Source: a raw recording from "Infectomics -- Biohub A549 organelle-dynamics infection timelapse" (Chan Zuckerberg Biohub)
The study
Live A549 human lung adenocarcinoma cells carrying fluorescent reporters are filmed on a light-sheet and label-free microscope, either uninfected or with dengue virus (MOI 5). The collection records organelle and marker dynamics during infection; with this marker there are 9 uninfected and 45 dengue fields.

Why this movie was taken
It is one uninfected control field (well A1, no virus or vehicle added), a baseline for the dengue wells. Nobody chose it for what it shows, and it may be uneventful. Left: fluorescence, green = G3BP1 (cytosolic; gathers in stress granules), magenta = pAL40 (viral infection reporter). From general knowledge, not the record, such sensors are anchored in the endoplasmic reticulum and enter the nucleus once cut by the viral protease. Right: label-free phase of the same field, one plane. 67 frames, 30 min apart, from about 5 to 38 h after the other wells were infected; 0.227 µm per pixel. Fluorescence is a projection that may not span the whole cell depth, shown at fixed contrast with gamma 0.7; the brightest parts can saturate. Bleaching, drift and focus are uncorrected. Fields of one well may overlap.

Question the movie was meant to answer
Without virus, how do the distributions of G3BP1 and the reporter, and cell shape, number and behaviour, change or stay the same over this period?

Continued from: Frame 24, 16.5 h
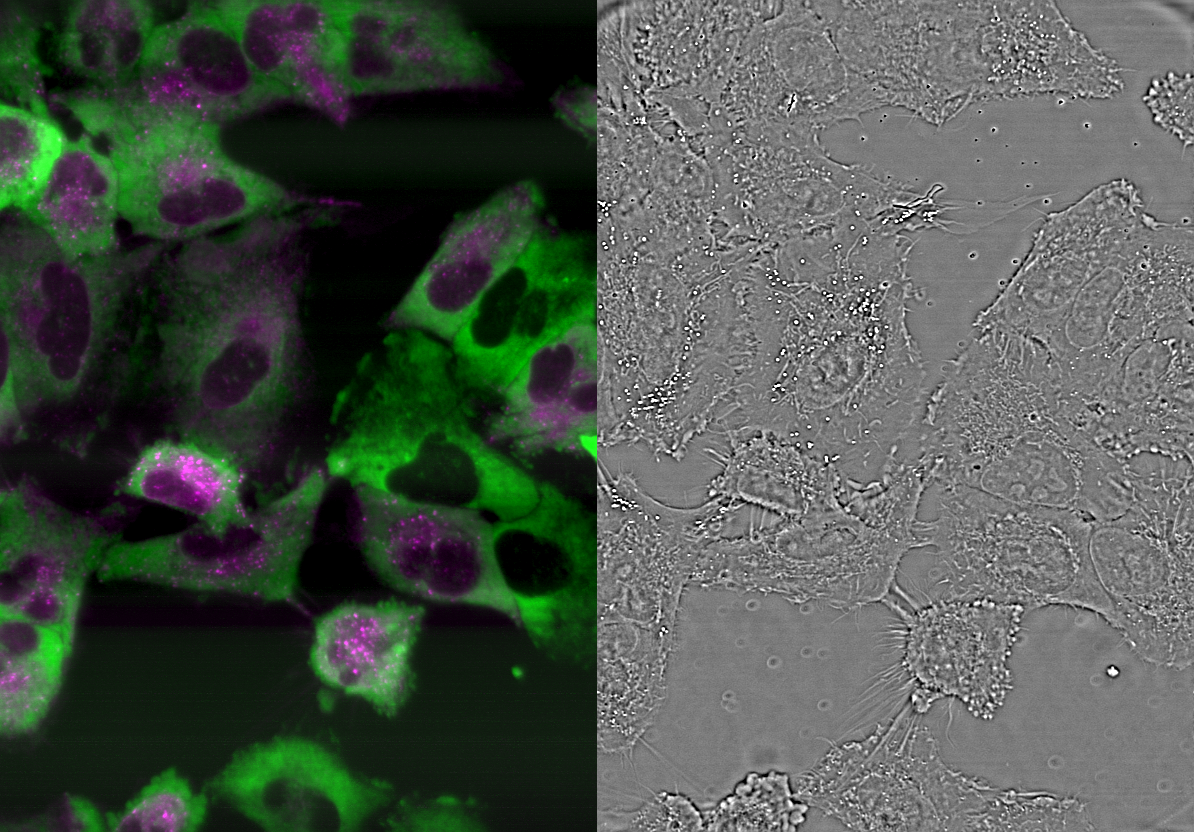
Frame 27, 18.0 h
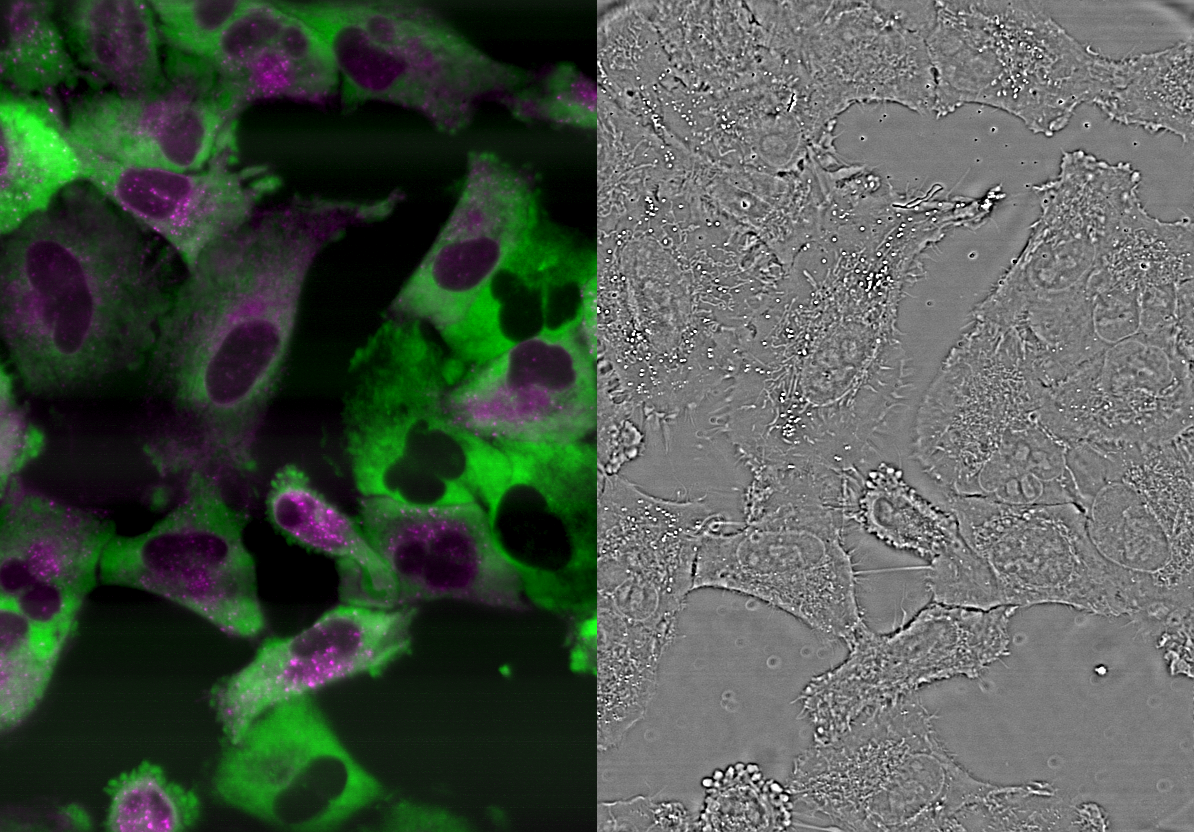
The punctate cell has turned its contractile episodes into migration. It detached from the spindle-shaped cell after 17.0 h, crossed the gap by 17.5 h on long retraction fibres, and by 18.0 h its narrow body trails a thin G3BP1-containing lamella pressed against the neighbour opposite. The recoiled cell below re-spread and elongated, and its G3BP1-free nucleus is again distinct from the puncta, supporting thickness as the cause of their earlier crowding. The spindle-shaped cell withdrew one extension and pushed a lobe toward it.

In the upper layer, a reporter-bearing cell stretched out and slid past its neighbour, ending in a ruffled front. The central flat cell narrowed and its nucleus smoothed into an oval, with granules now gathered at both nuclear ends; probably cytoskeletal tension shapes both.

Both G3BP1-rich sisters' nuclei became more deeply lobed, the lower one after 17.0 h, so this malleability persists about twelve hours after division. A cell at the lower edge is rounded and blebbing, with its fate unclear. G3BP1 remains dispersed, and reporter puncta stay cytoplasmic.

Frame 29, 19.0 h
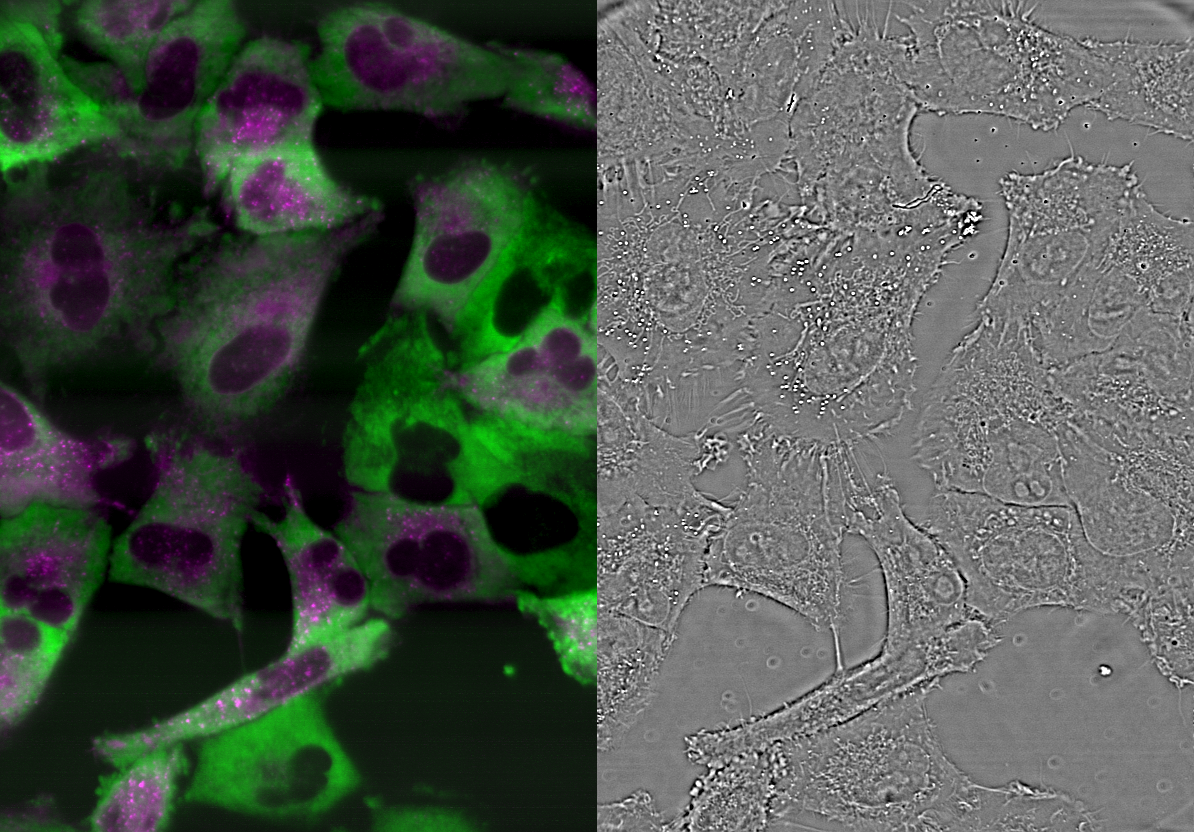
The cells are trading places quickly, with no stress response. The reporter-bearing cell in the upper layer moved steadily along the flat cells' margin, its nucleus travelling with it through 18.5 h, and ended compact against the central flat cell. A neighbour followed into the space behind. Puncta now crowd over its nucleus, probably because the cell is thicker. The central flat cell's tip briefly met the cell group across the gap at 18.5 h, then withdrew.

The punctate cell stopped blebbing by 18.5 h and stretched between the spindle-shaped cell's edge and the migrating cell, which elongated until it met the cell at the lower edge. That cell lost most blebs and spread, and no sister is now in view, so its rounding could be contractile or an out-of-view division.

Nuclei became lobed in the punctate cell, in the cell between the G3BP1-rich sisters and, more deeply, in the left-hand flat cell, all without visible division. Interphase deformation is therefore common, and mis-segregation is not needed to explain the sisters' lobes. G3BP1 remains dispersed.

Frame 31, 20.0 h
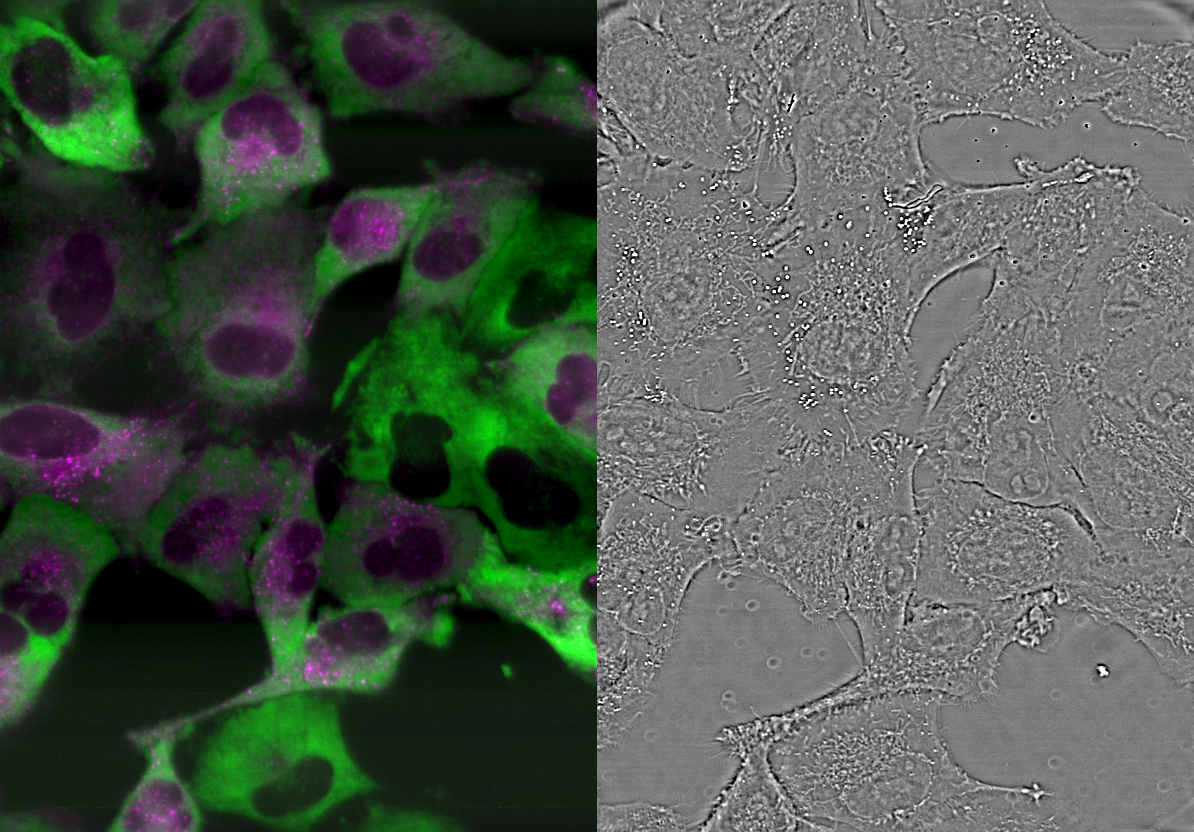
The cells are closing gaps by crawling, with no sign of stress. The reporter-bearing cell that had come to rest against the central flat cell crossed to the group opposite by 19.5 h and now bridges the two, trailing a thin process. Reporter looks strong over its nucleus, but puncta overlie it and the cell is compact, so thickness is likelier than true nuclear entry.

The migrating cell pushed out a blebby lobe by 19.5 h. Its nucleus moved forward and rounded up while its rear thinned to a tail that is still attached, unlike its earlier sudden release. The punctate cell closed the slit beside the spindle-shaped cell, and a reporter-rich cell spread in from the left.

As the bridging cell let go of it, the central flat cell's nucleus turned by about 45° within an hour, opposite to its earlier turn. The left-hand flat cell's deeply lobed nucleus drew back into a notched oval, and the lobes in the cell between the sisters look less separate. This supports reversible interphase deformation, probably from changing cytoskeletal tension. The lower sister's nucleus remains waisted. G3BP1 stays dispersed; the lower sister's bright marginal strip is probably a folded ruffle.

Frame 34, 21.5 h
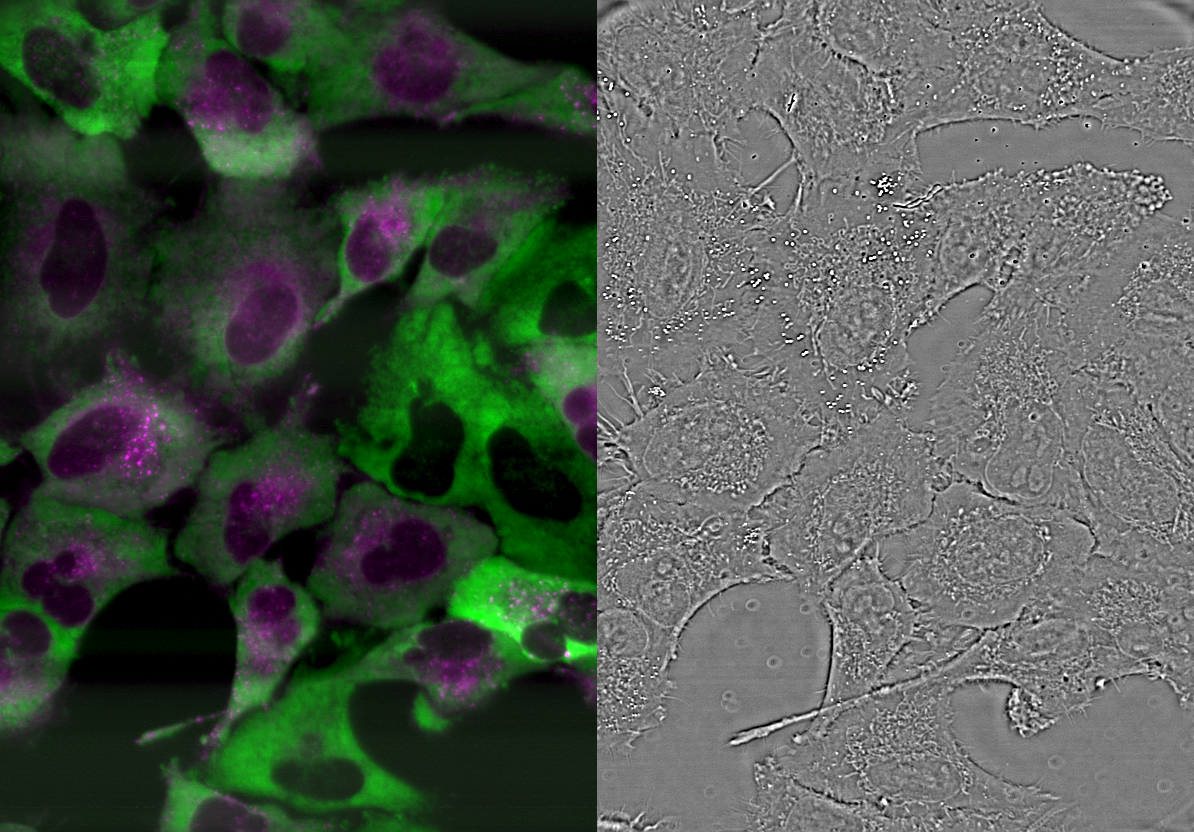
The cells are contracting and repositioning, with no sign of stress. The punctate cell released its upper extension by 20.5 h, drew its lobed nucleus toward its still-anchored lower end and ended teardrop-shaped, reopening a small gap. The migrating cell stretched away from it by 21.0 h, flattening its nucleus, then gathered beside the bright G3BP1 cell while its long tail stayed taut. The lower cell spread up toward it.

The bridging cell now shows a distinct nucleus with puncta gathered to one side, supporting overlap rather than reporter entry. The reporter-bearing cell above the flat cells crept into the group above, leaving a gap crossed by retraction fibres.

The central flat nucleus swung back by roughly 45° by 20.5 h and then kept turning the same way more slowly, so it rocks back and forth rather than spinning in one direction. The left-hand flat nucleus smoothed into an elongated oval, again pointing to reversible cytoskeletal forces. The lower sister's nucleus stays waisted; its marginal strip vanished within 30 minutes, fitting a transient ruffle. G3BP1 remains dispersed.

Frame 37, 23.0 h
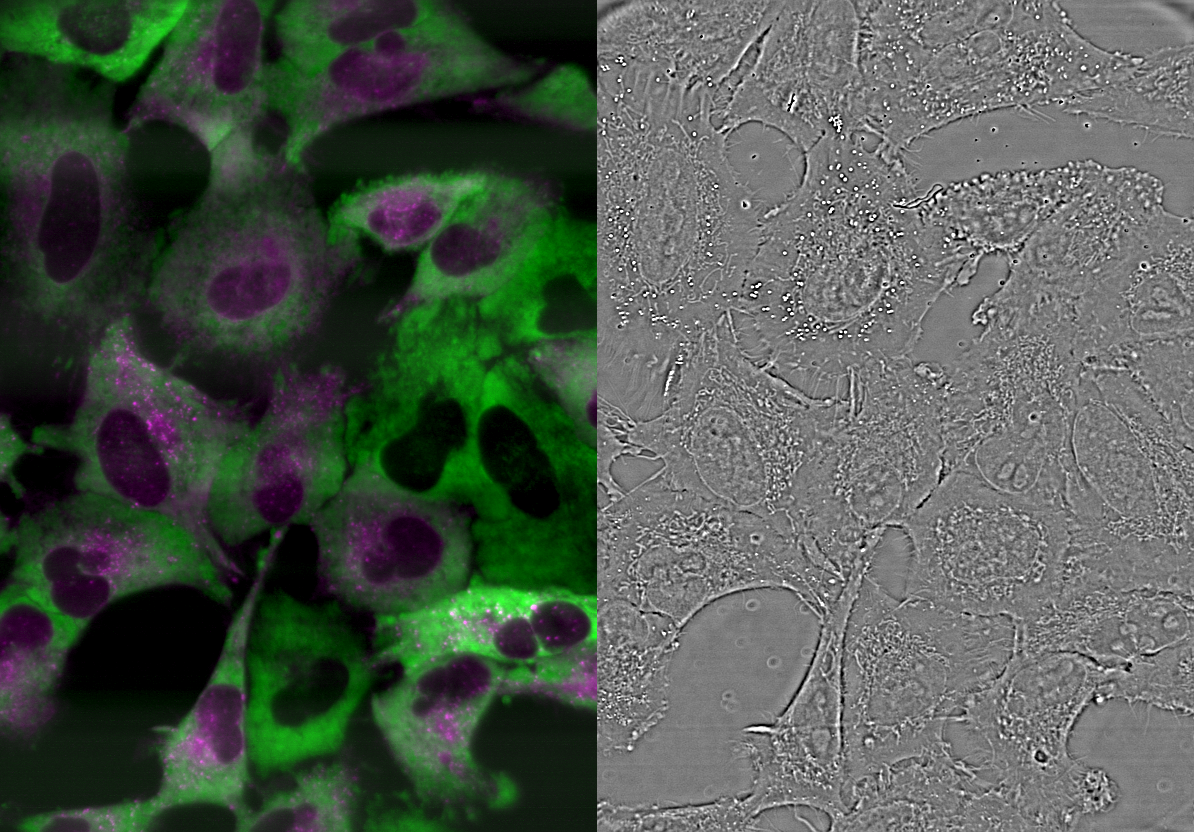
The cells are swapping places through coordinated release and advance, with no stress response. The migrating cell's taut tail let go by 22.0 h, leaving a small G3BP1-containing fragment, and its rear broadened into a lamella that had turned downward by 23.0 h. Stored tension probably drove that quick recoil. The punctate cell then slid away from its upper neighbours: its front spread first, its nucleus followed through 23.0 h, and its rear drew out into a thin, still-attached tail. The lower G3BP1-rich cell crossed it in the opposite direction, spreading up into the gap before its nucleus followed.

The reporter-rich cell on the left stretched toward the flat cells while its nucleus rotated. Its central neighbour also put out a broad process, leaving its nucleus at the rear. The central flat cell met the cell above by 22.5 h; its nucleus turned further and granules gathered around it. The bridging cell contracted, probably explaining its brighter G3BP1.

G3BP1 remains mostly diffuse; pale spots in the brightest cell could be reporter puncta overlapping it, so they are not evidence of stress granules.

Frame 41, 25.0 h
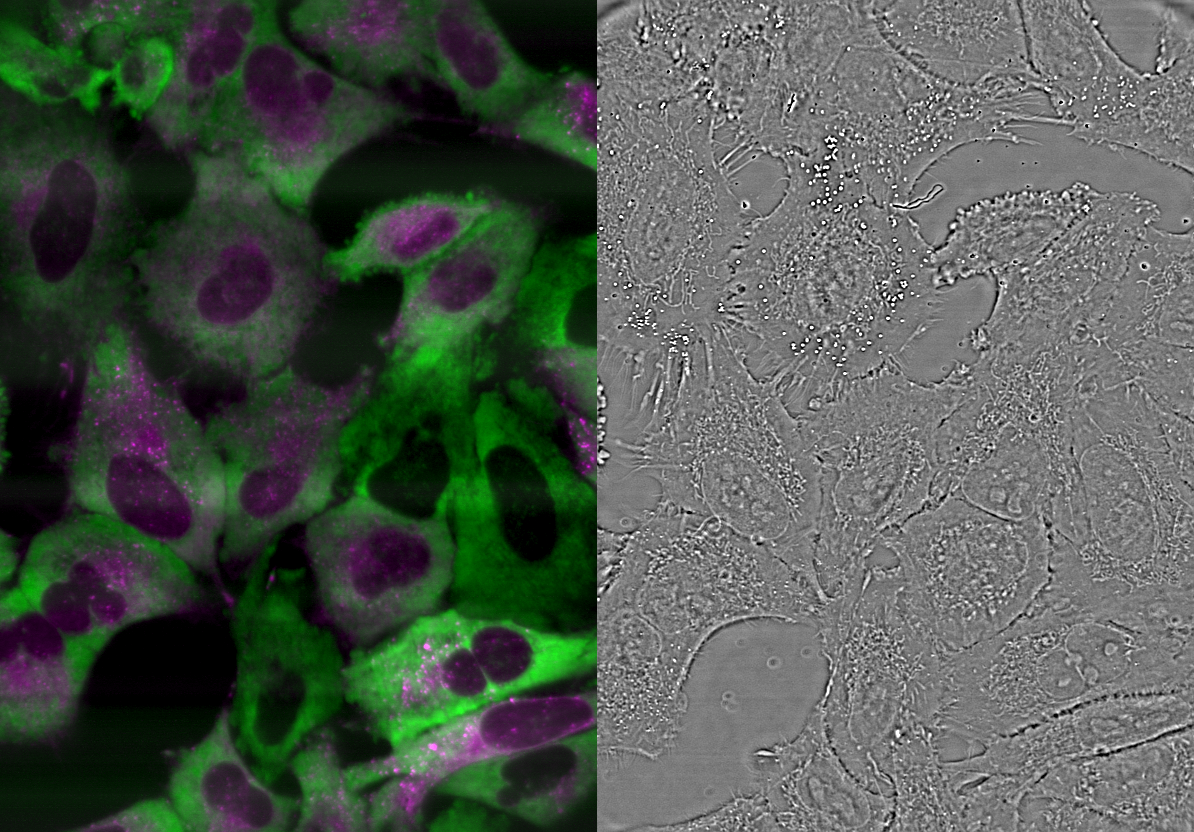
The cells are turning over their attachments again, with no sign of stress. The punctate cell's tail detached from its upper neighbours by 23.5 h, thinned, and by 24.5 h had left mainly reporter-containing beads, so this was gradual withdrawal rather than the sudden recoil seen earlier. The adjacent G3BP1-rich cell then narrowed, its nucleus elongating, and spread a tip into the vacated slit.

A reporter-rich cell wedged itself between the bright G3BP1 cell and the migrating cell. Its puncta-filled front led, its nucleus followed by 24.0 h, and that nucleus then stretched along the channel, probably squeezed by its neighbours.

At the upper-left edge, a G3BP1-rich cell was round and refractile at 24.5 h, while its signal dropped, and two blebbing bodies lie there by 25.0 h, probably a new division.

The bridging cell pulled back from the central flat cell, whose nucleus became notched, while the G3BP1-rich cells' waisted nucleus broadened. G3BP1 stays largely diffuse, and reporter puncta remain cytoplasmic.

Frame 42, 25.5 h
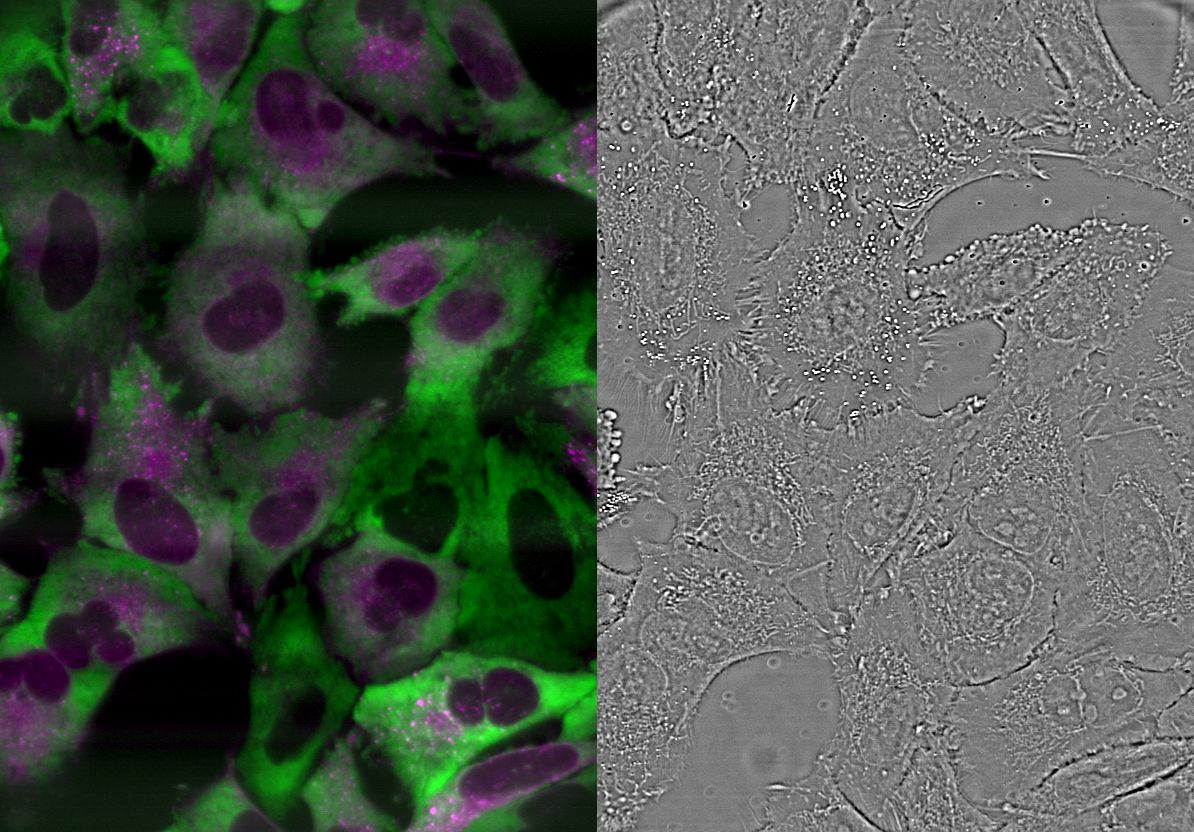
The division at the upper-left edge now looks well supported. Within 30 minutes, the two blebbing bodies have flattened into G3BP1-rich cells. Each has a lobed, G3BP1-free compartment, as expected once nuclear envelopes have re-formed and shut the protein out. A reporter-rich cell lies between them, so its puncta need not belong to either daughter. The lobes resemble those of the first division's daughters and may be a brief post-mitotic shape rather than a chromosome error.

In an upper-layer cell, by contrast, a small round compartment beside the main nucleus excludes G3BP1 and carries its own reporter rim. It has kept that form for hours without a division, so it is probably a micronucleus or a nearly detached lobe.

The bridging cell pushed its blebby tip back toward the central flat cell, partly reversing its withdrawal. The flat cell's edge pulled inward onto short retraction fibres, while its nuclear notch became shallower. The punctate cell's nucleus is now clearly lobed, with puncta gathered beside it, again favouring overlap over nuclear entry.

At the left edge a refractile, blebbing cell is now better in view, its fate unknown. All cells shifted downward together by about 7.5 µm, so this is field drift, not migration. G3BP1 remains diffuse.

